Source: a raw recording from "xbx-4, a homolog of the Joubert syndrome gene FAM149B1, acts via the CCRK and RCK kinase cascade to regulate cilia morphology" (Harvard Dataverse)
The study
The authors film GFP-tagged XBX-4, the worm homolog of the Joubert syndrome protein FAM149B1, in sensory cilia of live wild-type worms and dyf-18 mutants (DYF-18 is the worm CCRK kinase). Recordings cover amphid and AWA cilia in the head and phasmid cilia in the tail.

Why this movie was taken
It is one of many recordings collected for kymographs and particle velocity measurements. The deposit includes recordings used for kymographs and ones filed as not moving or discarded; which group this one belongs to is not stated, so movement should not be assumed. It shows a wild-type tail at the phasmid cilia. Grey is XBX-4::GFP, expressed from the xbx-4 promoter (promoter and tag order inferred from the file name); dendrites and tissue autofluorescence may also appear. Single plane, one channel, full field of 512 x 512 px at 0.133 µm per pixel (about 68 µm wide); 228 frames, 0.301 s apart, 0 to 68.3 s. No stimulus is recorded; age, immobilisation and body orientation are unknown. Lightly smoothed, fixed contrast with gamma 0.5 (brightest spots may clip), no bleach correction. Probably motion-aligned before deposit, so shifting black edges and whole-image jumps or rotations can be artefacts.

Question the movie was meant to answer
Where is XBX-4::GFP in wild-type phasmid cilia, and does any of it move along them during the recording?

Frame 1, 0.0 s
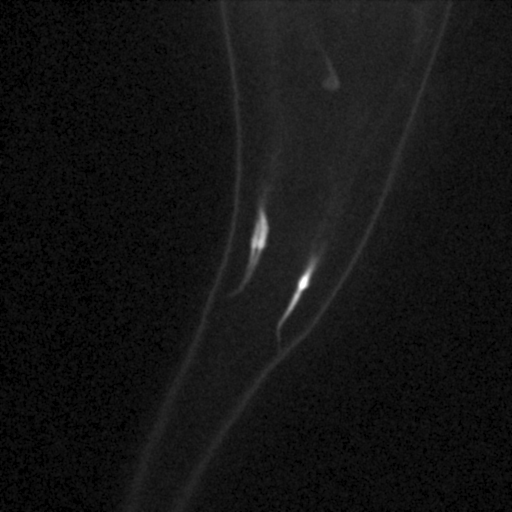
The cilia being filmed are the sensory endings of the phasmid neurons, which taste the environment at the worm's tail. Each side carries one phasmid sensillum, where PHA and PHB each send a dendrite tailward, ending in a cilium wrapped by sheath and socket glia and running toward a pore in the cuticle. In worm cilia generally, kinesin-II and OSM-3 carry IFT trains outward at roughly 0.5 to 1.3 µm/s and dynein returns them, so cargo appears as diagonal tracks in a kymograph. DYF-18/CCRK-type kinases help set cilium length and structure. The movie asks whether XBX-4 rides these trains or stays put.

At the start, XBX-4::GFP is concentrated in the two sensilla and only faint in the dendrites leading to them. In one sensillum two parallel strands are partly resolved, probably the PHA and PHB cilia; in the other they overlap or lie in a single line. The signal peaks in a swelling, probably near the ciliary base, and fades tailward, so the protein seems proximally enriched. The faint last stretch reaching the cuticle could be distal cilium or autofluorescent pore channel. A dim teardrop farther anterior may be another ciliated ending, possibly PQR. One frame cannot show transport.

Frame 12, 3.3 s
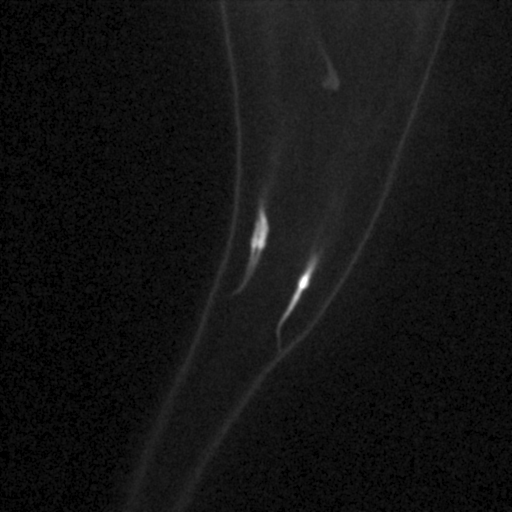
XBX-4 keeps the same distribution in both phasmid sensilla over these three seconds: the swelling remains brightest, the signal still fades tailward, and the two strands of the partly resolved pair hold their positions. The protein therefore behaves as a standing pool near the presumed ciliary base, either anchored there or exchanging at a balanced rate that leaves its profile unchanged.

At typical worm IFT speeds, a train would travel about 1.7 to 4.3 µm in this time, a good part of the roughly 7 µm between the swelling and the bend in the brighter sensillum. No separate spot can be followed over such a distance. That does not exclude transport, because weakly loaded or closely spaced trains could be hidden by the steady signal, and the brightest swelling may be clipped. The slight changes at the faint distal tip and in the possible PQR ending are better explained by focus than by XBX-4 redistribution.

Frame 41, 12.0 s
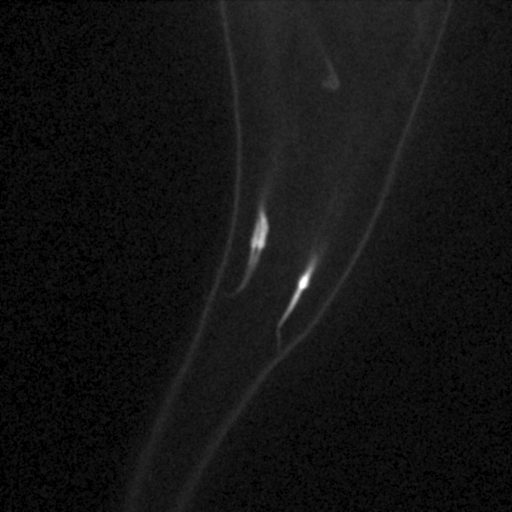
XBX-4 keeps its proximally weighted distribution for another 8.7 s, but part of it is now seen to move. Faint brighter and darker patches, only a few percent of the local standing signal, shift tailward along the tapers of both sensilla at roughly 1 µm/s. That direction and speed fit anterograde IFT trains, so some XBX-4 probably rides with them. The patches are too dim and crowded to pick out as spots in single frames.

The swelling stays brightest in each sensillum and neither it nor the tailward taper visibly fills or empties, so outward traffic must be small or balanced by return and resupply. No matching flow back toward the base is resolved, although returning protein could be dimmer or more dispersed. The standing pool may be tethered or exchanging.

The possible PQR ending dims by about 15%, more than the faint distal stretches do, which suggests a slow focus drift or bleaching rather than XBX-4 leaving this cell.

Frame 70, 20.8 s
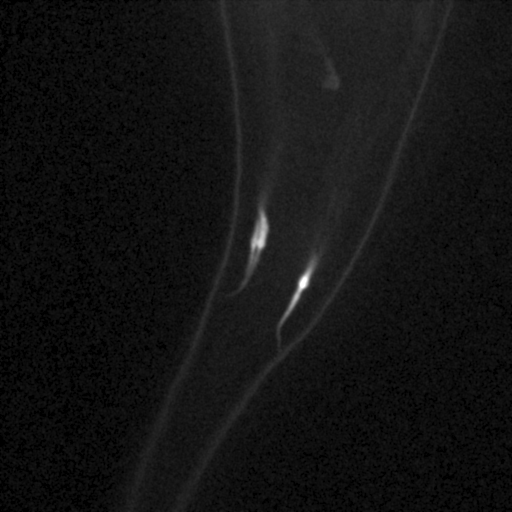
XBX-4 keeps the same proximally weighted profile after another 8.8 s while faint patches of it continue to move tailward at about 1 µm/s along the tapers of both sensilla. The swelling remains brightest and the two strands of the resolved pair keep their spacing, so this outward traffic leaves no net change. A small moving fraction, probably carried by anterograde IFT, therefore passes through a much larger standing signal. Return by dynein or diffusion probably closes the balance, but no inward movement can be separated here.

The faint distal stretches hold nearly the same average brightness through this interval and the possible PQR ending barely changes. Moment-to-moment differences near the cuticle are close to the noise of so weak a signal, so they show neither delivery of XBX-4 to the tips nor its loss from them.

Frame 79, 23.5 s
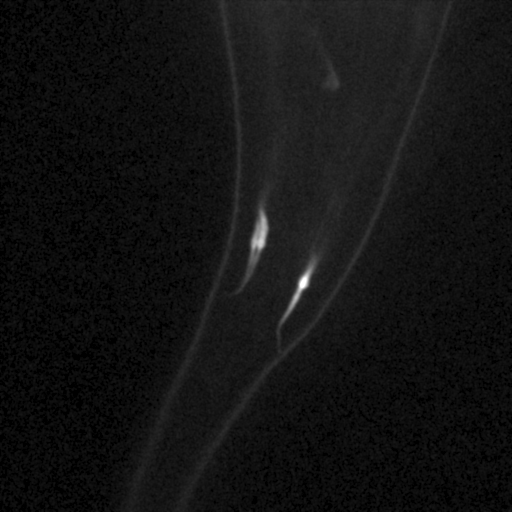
XBX-4 shows no visible redistribution over these 2.7 seconds. In both phasmid sensilla the swelling remains brightest, the paired strands keep their spacing, and the tailward taper persists through the bend. A train at typical IFT speeds would advance about 1.4 to 3.5 µm, yet so short a stretch does not separate outward movement from noise by itself.

That is a limit of contrast rather than evidence that the traffic seen just before has stopped: moving patches differ from the standing signal by only a few percent, and several must be combined before their direction shows. The picture stays one of a large proximal pool with a small moving fraction. The slight softening of the faint distal stretches is within their ordinary fluctuation, so it need not mean XBX-4 is retreating toward the base.

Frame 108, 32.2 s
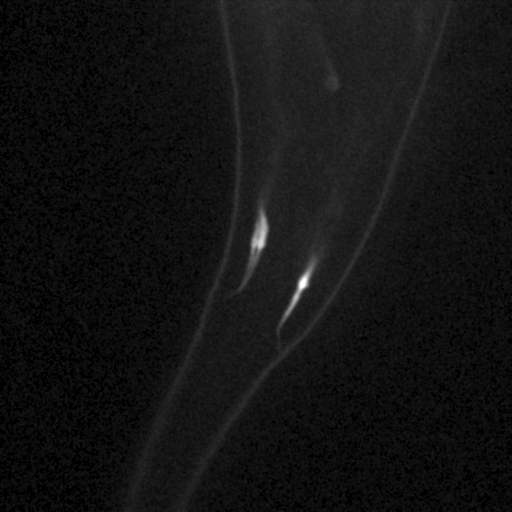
XBX-4 still holds its proximal pool after another 8.7 s. The swelling remains brightest in both phasmid sensilla and the main taper keeps its length. Tailward movement at IFT-like speed is only weakly separable in this interval, so it neither adds much to nor contradicts the outward traffic seen earlier.

The main change is at the unpaired sensillum's faint terminal stretch. It brightens briefly near 27.7 s, then drops within about 2 s and stays roughly 30% dimmer than at 23.5 s. The possible PQR ending also continues a slow decline, about 15% here, and looks rounder. The paired sensillum's terminal stretch does not share this loss on average. One tip and a separate cell dimming while the other sensillum holds its signal points to a small tilt or focus drift, probably with some bleaching, rather than coordinated retrieval of XBX-4 or ciliary shortening. A train arriving at the tip could explain the brief brightening, but that is a guess.

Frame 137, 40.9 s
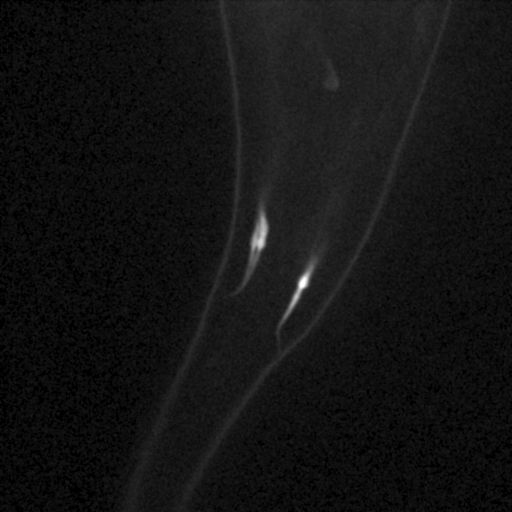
XBX-4 again shows outward traffic within its standing proximal pool during these 8.7 seconds. Faint patches move tailward along the tapers at close to 1 µm/s, as IFT trains would, while the swellings, the resolved strands and the length of the tapers stay the same. Supply from the base and loss from the cilium must therefore be nearly matched, whether by return, diffusion or exchange in the cytoplasm.

The unpaired sensillum's terminal stretch recovers only partly from its earlier dimming and the paired sensillum's stretch is little changed. The possible PQR ending looks more like a teardrop in single frames but does not regain brightness, so bleaching and slow focus drift both remain possible there. The persistence of both faint distal stretches argues against ciliary shortening or regrowth.

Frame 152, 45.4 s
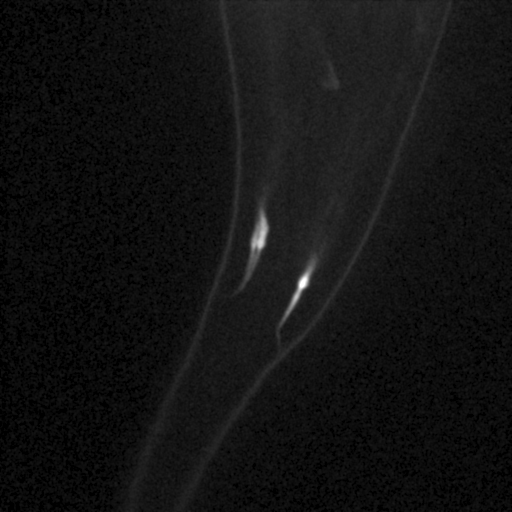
XBX-4 now shows its clearest outward movement. In the paired sensillum a patch about 10% brighter than the local standing signal leaves the region just beyond the swelling at about 42 s and advances roughly 3 µm along the strands by 45.4 s, at about 0.9 µm/s. In the unpaired sensillum a weaker patch moves the same way at about 0.7 µm/s. Steady travel away from the base at this speed fits an anterograde IFT train carrying XBX-4; diffusion would spread the patch instead of moving it in one direction.

The swelling remains brightest in both sensilla and the taper keeps its shape, so even a relatively bright train is a small part of the total. The faint terminal curve of the paired sensillum softens, probably a focus change, while the possible PQR ending holds its level. Whether the basal pool is tethered or exchanging remains open; photobleaching recovery would test that.

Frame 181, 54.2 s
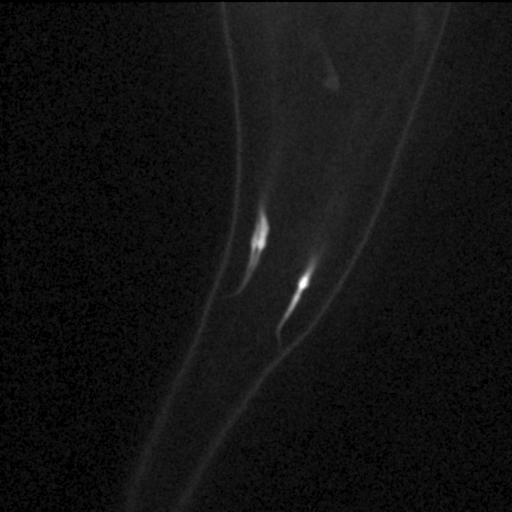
XBX-4 continues to move outward through its standing proximal pool in these 8.8 seconds. The bright patch that entered the paired sensillum keeps travelling tailward until about 47.5 s, and fainter movement at roughly 1 µm/s continues afterwards. In both phasmid sensilla the swelling stays brightest and the taper neither fills nor empties, so this probable IFT traffic is balanced. Protein returning to the base is still not resolved.

The paired sensillum's faint terminal curve comes and goes without a lasting change, which does not suggest shortening. The possible PQR ending keeps the thin process that has run anteriorly from it since the start. That fits PQR, whose dendrite runs tailward and whose ciliated tip projects into the body cavity beside the left phasmid (PMC3176756), although the cell body is not visible here.

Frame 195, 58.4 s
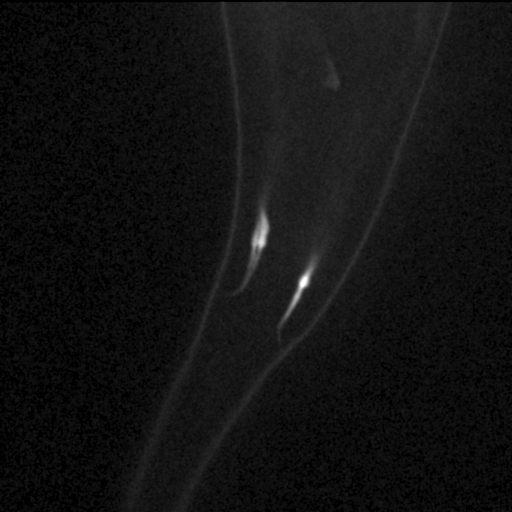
XBX-4 moves outward clearly in the unpaired sensillum. A patch about 6% brighter than the local standing signal starts along the taper at about 56 s and has run through most of it by 58.4 s, at about 1.4 µm/s, close to the upper end of typical IFT speeds. Weaker outward movement also appears in the paired sensillum. The swellings and taper profiles hold steady, so the trains carry only a small share of the XBX-4 present.

In the paired sensillum, the two strands emerge from the tailward end of the swelling. The swelling could therefore include the dendrite endings just before the cilia, as well as the ciliary bases. In these neurons IFT motors and cargo are held as a diffusing pool in the periciliary compartment before they join trains (PMC11043347), and XBX-4 may do the same.

The paired sensillum's terminal curve is somewhat clearer while the other's tip is slightly dimmer, a small difference that a tilt or focus change would explain.

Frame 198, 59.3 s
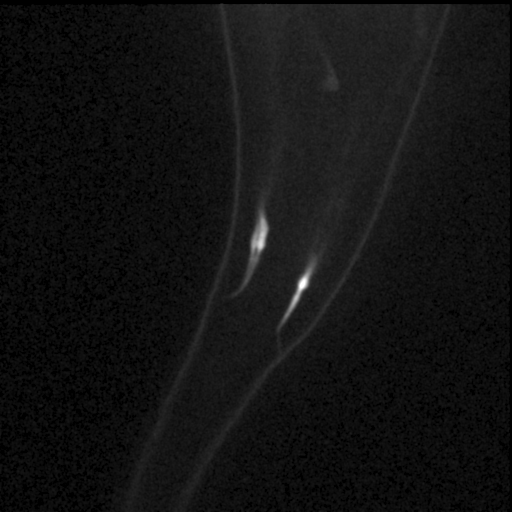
XBX-4 stays in its proximal pool over these 0.9 seconds. A typical IFT train would advance only about 0.5 to 1.2 µm, so this step is too short to test for transport or redistribution. A faint lengthwise division within the paired sensillum's swelling, ending in two brighter points where the strands begin, suggests that it contains two adjacent pools, probably one each from PHA and PHB.

The faint terminal stretches look slightly different in shape, but their brightness changes no more than it usually does from one moment to the next. Such weak signal gives no reliable evidence of tail tilt, XBX-4 delivery or ciliary growth on this time scale.

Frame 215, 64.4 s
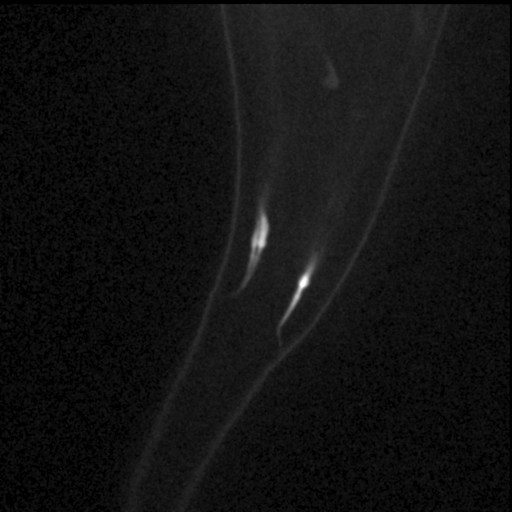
XBX-4 holds its proximal pool in both phasmid sensilla over these 5.1 seconds, with the swelling still brightest and the taper keeping its shape. Outward movement cannot be separated from noise in this interval alone. Because earlier intervals showed patches travelling tailward at IFT-like speed, this may mean only that fewer or dimmer trains passed; the length of the interval would otherwise allow one to cover about 2.6 to 6.6 µm.

The two strands of the paired sensillum remain separate just tailward of the swelling, supporting the reading that PHA and PHB each contribute a cilium with its own XBX-4 pool. These strands brighten slightly while the terminal curve of the same sensillum fades. The proximal cilia may have come into better focus as the tip left it; ciliary remodelling would be unlikely on this time scale.

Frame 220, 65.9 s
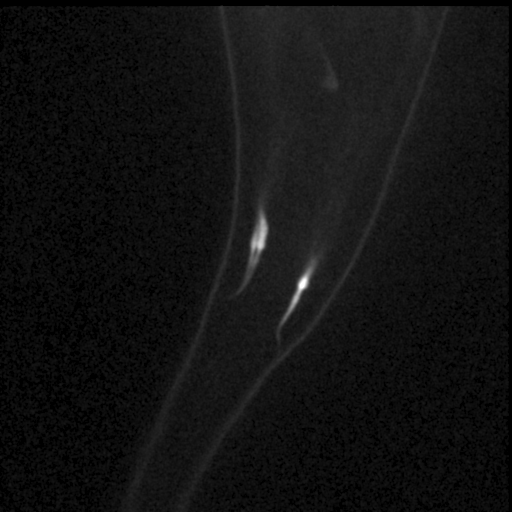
XBX-4 keeps its standing proximal pool over these 1.5 seconds. The swellings, the divided strands of the paired sensillum and both tapers are unchanged. A typical IFT train would advance about 0.75 to 2 µm, too little here to separate faint moving patches from noise.

The faint terminal stretch of the paired sensillum seems to come and go between successive moments, but averaged over about 2 s it is present and little changed. Its outermost part is so weak that where it appears to end shifts by a few tenths of a micrometre to about 1 µm between moments. The visible end is therefore set largely by noise and is a poor measure of ciliary length or XBX-4 arrival. The possible PQR ending and its process also keep their level.

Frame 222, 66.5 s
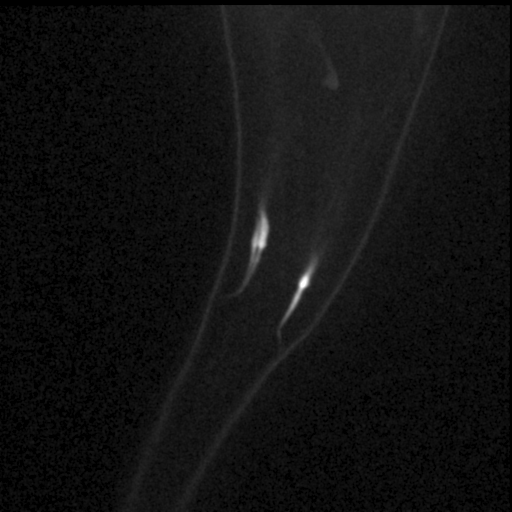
XBX-4 stays in its standing proximal pool over these 0.6 seconds: the swellings, the two strands of the paired sensillum and both tapers are unchanged. A typical IFT train would advance only about 0.3 to 0.8 µm, so this step is too short to test transport.

The paired sensillum's faint terminal stretch looks more complete and hooks toward the cuticle, but its measured brightness is no greater than its ordinary fluctuation allows. The same holds for the other sensillum's tip and the process leading to the possible PQR ending. A persistent but very dim distal cilium or pore channel, seen more or less completely from moment to moment, explains this without XBX-4 delivery, growth or a tail movement.

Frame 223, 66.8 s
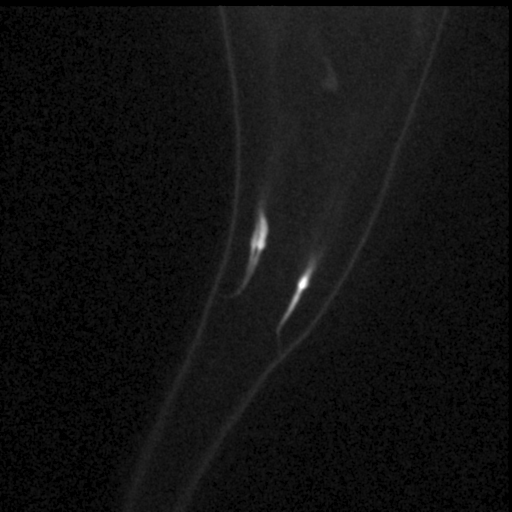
XBX-4 keeps its standing proximal pool over this 0.3 s step, with the swellings, the two strands of the paired sensillum and both tapers unchanged. A typical IFT train would advance only about 0.15 to 0.4 µm, so this step says little about transport.

A faint terminal stretch can be followed toward the cuticle in both sensilla. The unpaired one meets the body outline where the phasmid pore probably lies. Neither tip gains signal beyond its usual fluctuation, and the possible PQR ending is not reliably dimmer, so this instant shows no tilt or growth.

Beyond the bend, the unpaired sensillum's signal is only about as bright as the body cuticle. The last stretch could therefore be the cuticle-lined pore channel rather than XBX-4 in a distal cilium. PHA and PHB cilia are about 8 µm long (PMC11043347), so a cilium starting near the swelling's peak would end only 1 to 2 µm past the bend, short of the cuticle; sparse XBX-4 in a longer cilium would look similar.

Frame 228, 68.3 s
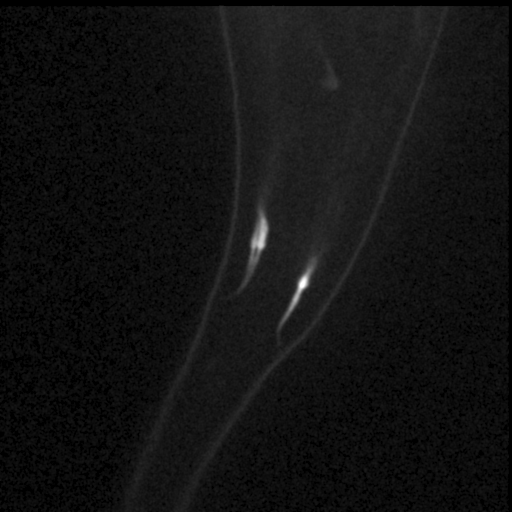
XBX-4 ends the recording in the same standing proximal pool: the swellings, the two strands of the paired sensillum and both tapers are unchanged over these 1.5 seconds. A typical IFT train would advance about 0.75 to 2 µm, too little to show movement here. The terminal stretches look fainter at the last moment, but the body outline beside the presumed pore does not shift measurably, so there is no independent sign that the tail tilted.

Over 68 seconds, XBX-4 combines a large pool near the presumed ciliary bases with a small fraction moving outward along both sets of cilia at about 1 µm/s, as expected for anterograde IFT. Movement back toward the base was not resolved, though the steady profile requires some return or loss. The paired strands ended slightly brighter, while the unpaired tip and the possible PQR ending lost about 40% of their signal, far more than the roughly 15% loss across the tissue. Bleaching plus a slow tilt or focus drift fits this better than XBX-4 redistribution.

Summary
The phasmid neurons PHA and PHB sense chemicals at the tail through cilia that, as known from other work, are built and maintained by IFT. Throughout this movie (0 to 68.3 s), XBX-4::GFP is concentrated in a swelling near the presumed ciliary base of each sensillum. It weakens tailward along the cilia and is faint in the dendrites. In one sensillum, two strands emerge from the swelling, probably the PHA and PHB cilia.

Within this steady profile a small fraction of XBX-4 moves. Faint patches travel tailward along both tapers at about 0.95 µm/s, most clearly in the paired sensillum from about 42 to 47.5 s and in the unpaired one from 56 to 58.8 s. They add only a few percent, at most about 10%, to the local signal, so they are hard to see by eye. Supply and loss must be nearly balanced.

The faint endings change slowly. The unpaired terminal stretch and the possible PQR ending lose about 40% of their signal, the first partly in a drop near 29 s, while tissue loses about 15% and the paired strands gain about 8%. Bleaching plus a slow tilt or focus drift is the likeliest cause. Brief flickering of the outermost tips, as at 65.9 to 68.3 s, is close to noise and shows neither growth nor shortening.

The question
The movie answers both parts. XBX-4 peaks at the presumed ciliary base and extends more weakly along the cilia, as at 0.0, 23.5, 54.2 and 68.3 s. The exact compartment is uncertain without a transition-zone marker, and the faintest distal signal could include autofluorescent pore channel.

Some XBX-4 does move. Outward movement at about 0.95 µm/s (plausible ranges 0.8 to 1.15 µm/s in the unpaired sensillum and 0.7 to 1.0 in the paired one) stands well above chance. It is absent along the body cuticle, and another wild-type tail shows the same direction and speed. It is clearest from 3.3 to 20.8 s and from 32.2 to 58.4 s; other stretches are too short or too noisy to show it alone. Return toward the base is not resolved, which does not exclude it. Most of the signal remains a standing pool, either tethered or exchanging in balance.

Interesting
1. The outward speed fits anterograde IFT, so XBX-4 is probably a passenger or partner of IFT trains. In these neurons slower kinesin-II carries trains across the transition zone and is gradually replaced by faster OSM-3 (PMC11043347); about 1 µm/s would suit trains carrying both. Confidence is high for movement, moderate for IFT. Two-colour imaging with an IFT protein and kinesin mutants would test it.

2. In the paired sensillum, most XBX-4 lies anterior to where the two strands separate, and in both sensilla the signal dips about 1.3 to 1.7 µm beyond the peak before a small shoulder. Part of the pool may occupy the periciliary compartment, where IFT motors and cargo diffuse before joining trains (PMC11043347), and the dip may lie near the transition zone. Confidence is low to moderate. Transition-zone and periciliary markers would place it, and photobleaching the swelling would test tethering against exchange.

3. In the unpaired sensillum, XBX-4 falls steadily along the cilium to a bend about 6.5 µm beyond the peak, leaving a faint stretch of about 3 µm to the cuticle. PHA and PHB cilia are about 8 µm long (PMC11043347), so the last part may be pore channel rather than cilium. Confidence is low, because depth could also dim it. A distal-segment marker, a z-stack and a GFP-negative worm would test this.

4. A dimmer teardrop with an anterior process, visible from the start, may be the PQR ending, which projects into the body cavity beside the left phasmid (PMC3176756). XBX-4 may therefore also serve a neuron other than PHA and PHB. Confidence is low to moderate; a gcy-36 promoter marker, active in PQR, would test its identity.

